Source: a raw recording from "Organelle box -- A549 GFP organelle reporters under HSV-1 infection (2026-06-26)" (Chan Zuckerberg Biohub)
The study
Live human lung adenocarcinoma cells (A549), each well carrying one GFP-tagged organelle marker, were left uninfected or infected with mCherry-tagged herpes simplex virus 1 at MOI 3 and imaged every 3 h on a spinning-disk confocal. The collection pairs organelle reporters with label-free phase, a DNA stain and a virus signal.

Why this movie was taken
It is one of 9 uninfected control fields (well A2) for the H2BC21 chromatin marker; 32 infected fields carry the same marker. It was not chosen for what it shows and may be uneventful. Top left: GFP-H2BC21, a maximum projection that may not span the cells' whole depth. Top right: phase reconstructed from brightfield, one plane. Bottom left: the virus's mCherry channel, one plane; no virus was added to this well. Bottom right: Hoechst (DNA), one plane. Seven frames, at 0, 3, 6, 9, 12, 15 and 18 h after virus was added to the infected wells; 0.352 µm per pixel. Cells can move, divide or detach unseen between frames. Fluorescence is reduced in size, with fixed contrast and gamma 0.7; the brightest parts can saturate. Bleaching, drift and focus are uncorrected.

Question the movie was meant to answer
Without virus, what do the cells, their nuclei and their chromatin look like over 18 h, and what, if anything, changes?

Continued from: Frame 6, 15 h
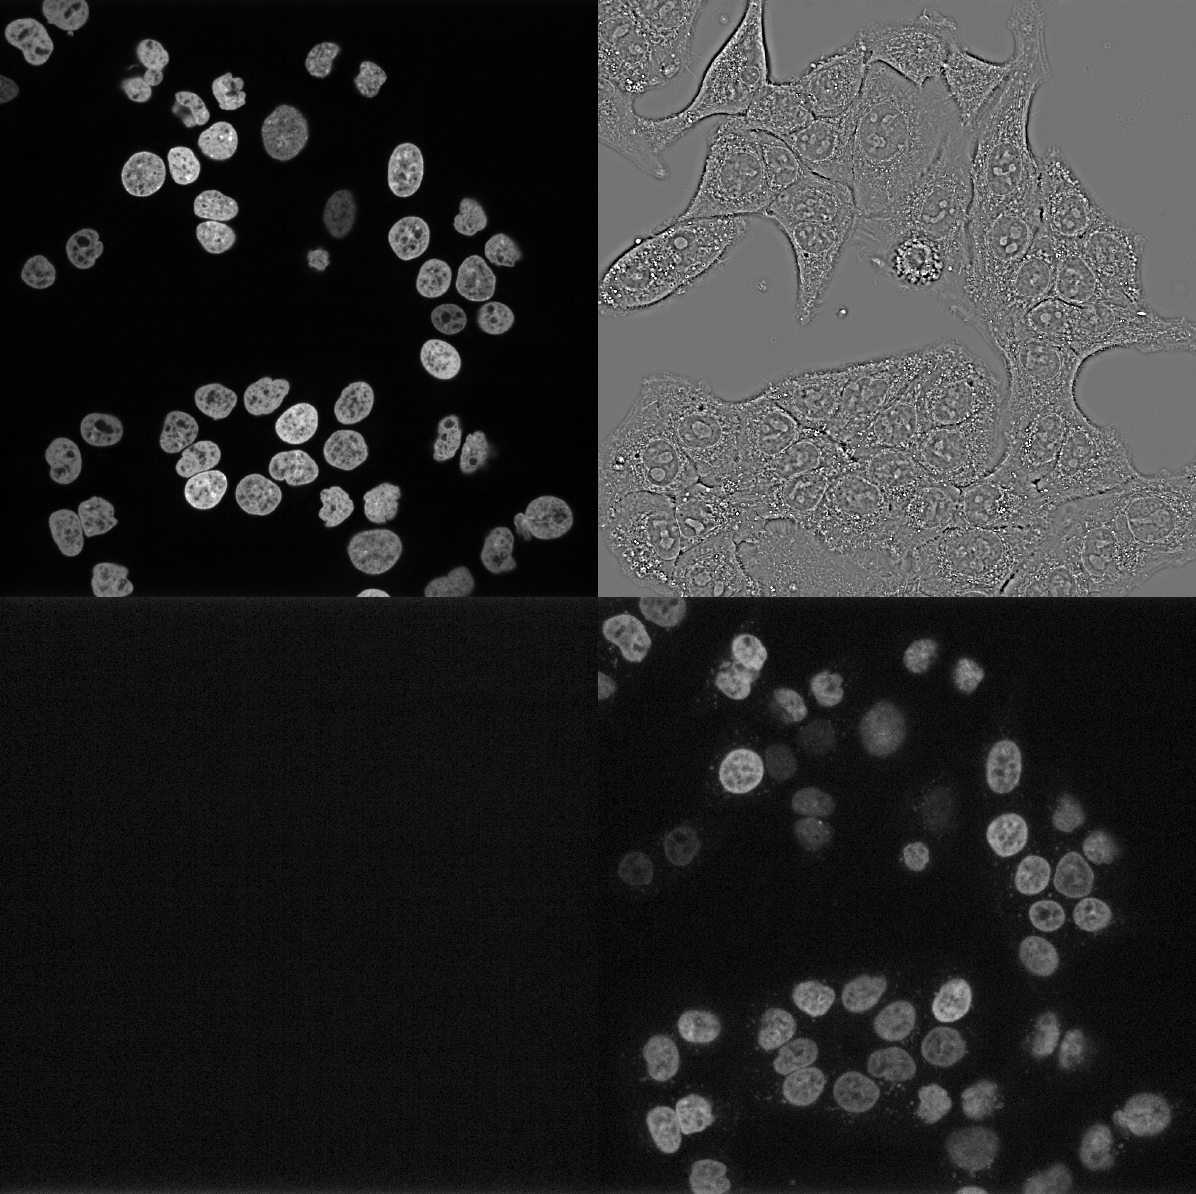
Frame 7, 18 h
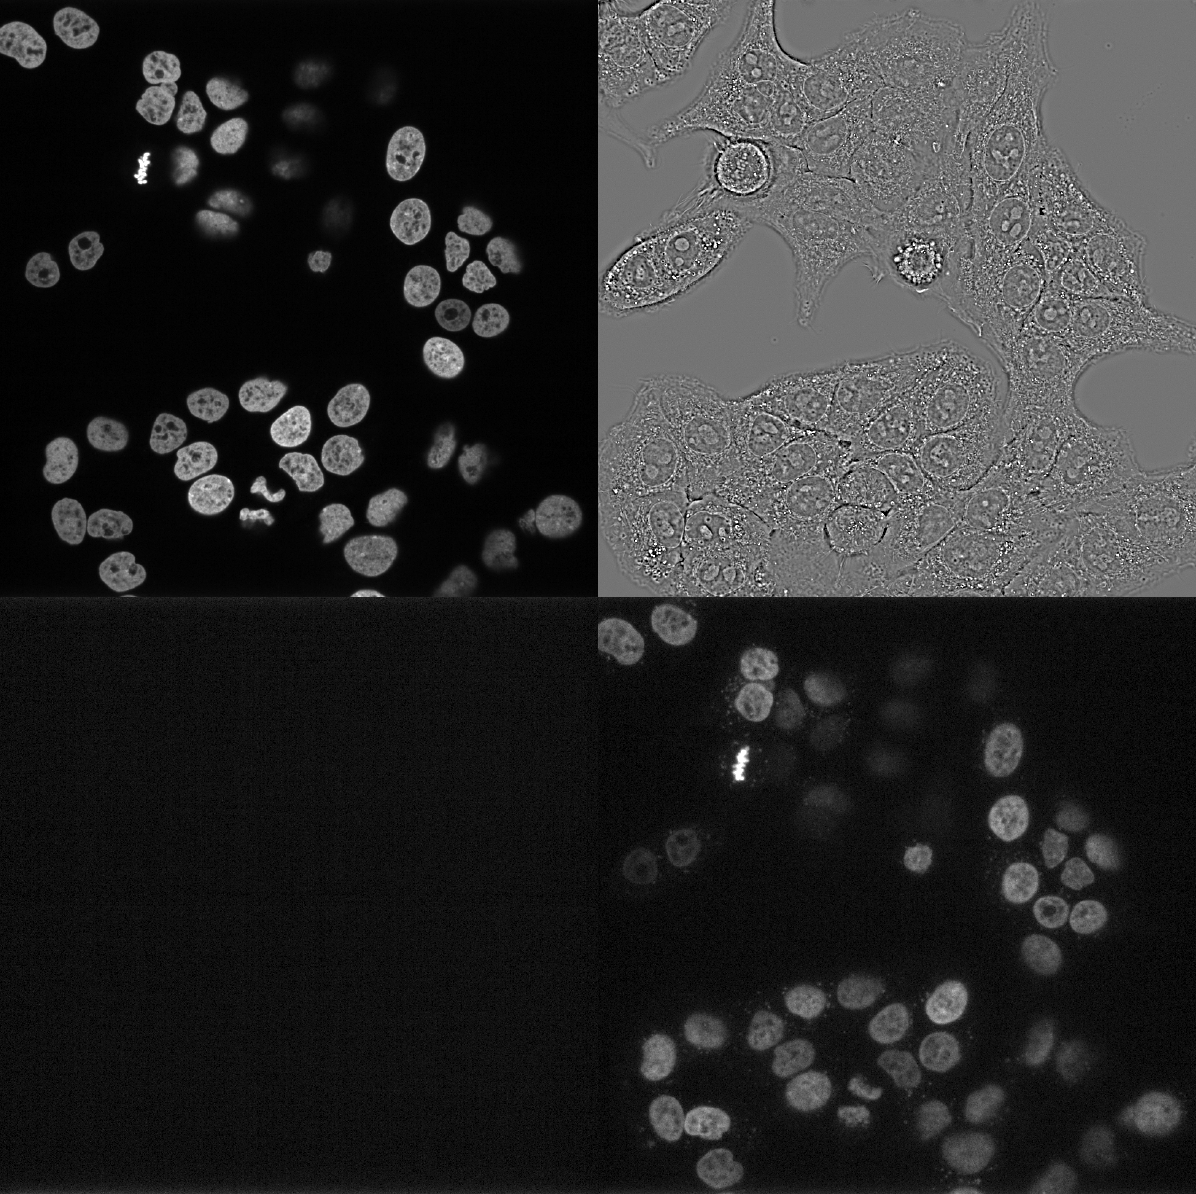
Division continues, and this frame catches cells within mitosis. At the left edge of the upper island, a cell has rounded while still tethered by thin fibres. Its nucleus, which had grown from about 140 to 230 µm² by 15 h, is now a dense, narrow histone and DNA plate, consistent with metaphase seen edge-on. In the lower island, one nucleus became two compact, curved chromatin masses in neighbouring rounded cells, as in telophase or very early G1. In the right-hand island, another gave two small, irregular nuclei, slightly further along. The large upper-island nucleus was replaced by two dim ones within separate cell outlines, so it too probably divided, though blur limits detail; a focus shift probably explains the local dimming.

The tailed cell has flattened further, and its two nuclei have enlarged, with nucleoli visible in phase and the small body still between them. That is healthy interphase structure, so death is now unlikely; binucleate cell or adjacent sisters both remain possible. The isolated pair still shares one outline, keeping failed cytokinesis possible. The rounded cell never divided, and its small chromatin mass is far less dense than the metaphase plate, so it is more likely dead or dying than arrested in mitosis. With mCherry absent, compact, notched and lobed chromatin here belongs to the uninfected baseline.

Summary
Uninfected A549 cells grew through nuclear enlargement, division and renewed spreading. Countable nuclei rose from about 37 at 0 h to about 53 at 18 h, though some crossed the field edge, and cells covered about 55% of the field at 0 h and 70% at 18 h. Two divisions finished by 3 h, and the daughters' indented nuclei rounded and enlarged by 6 h as chromatin decondensed. None was evident at 6 h, and at 9 h only one probable daughter appeared, at the lower edge. Meanwhile nuclei that would later divide grew by roughly 30-50%, one from about 210 to 320 µm² by 12 h. Three divisions were completed by 12 h and seven more by 15 h. At 18 h one rounded cell held a metaphase-like plate, and at least two other nuclei had been replaced by daughter pairs.

Spreading was gradual, and the islands merged mainly between 9 and 15 h. Interphase chromatin stayed mottled, with dark gaps at the nucleoli. One rounded cell kept a small chromatin mass from 6 h without dividing and is probably dead or dying. A tailed cell ended with two nuclei and a small body and stayed attached throughout.

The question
Largely answered for this field. Without virus, most cells stay spread and attached, with oval, mottled nuclei (0, 6 and 9 h). The main change is proliferation: nuclei enlarge (0 to 12 h), division rises (12 and 15 h), and compact, lobed daughter nuclei become smoother (3 to 6 h). The virus channel stays empty and no general redistribution of chromatin to the nuclear rim appears. In one infected field with the same marker, by contrast, several nuclei are hollow chromatin rings by 6 h, most by 12 h, and cell cover falls to about 36%. Three-hour sampling hides most mitoses and makes some lineages uncertain. Late blur in the upper island limits judgement of chromatin there, and dimmer Hoechst cannot be read as DNA loss.

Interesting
1. Division lagged early, then surged. Three other fields of this well agree: automated nuclear counts rose only 5-12% by 6 h but 57-60% by 18 h (36% here), though those fields resumed by 9 h. Fields of one well are not independent. Handling, dye or light may have delayed mitosis; a related far-red Hoechst probe blocks cells in G2 (PMC5962532). The timing is fairly sure; the cause is not. Compare dye-free or low-light wells with a cell-cycle reporter.

2. The tailed cell rounded and showed lobed chromatin at 3 h, seemed to lose nuclear material at 9 and 12 h, then showed two nuclei joined by a small body at 15 and 18 h. Haze beside the sharp part at 6 and 9 h, and fuller DNA than histone bodies at 12 h, suggest the loss was a depth effect. Survival as a binucleate, micronucleated cell after faulty mitosis is plausible; confidence is moderate. Image every 5 min in depth with membrane and lamin reporters.

3. Hoechst faded unevenly. From 3 to 18 h the isolated pair lost about 90% of its signal, against about half for the typical nucleus, while its histone signal fell by less than half. Equal light should bleach neighbours similarly, so dye efflux is possible: a minority of A549 cells excludes Hoechst and expresses high ABCG2 (PMC6000669). The single Hoechst plane remains an alternative; confidence is low to moderate. Test with an ABCG2 inhibitor and Hoechst z-stacks.

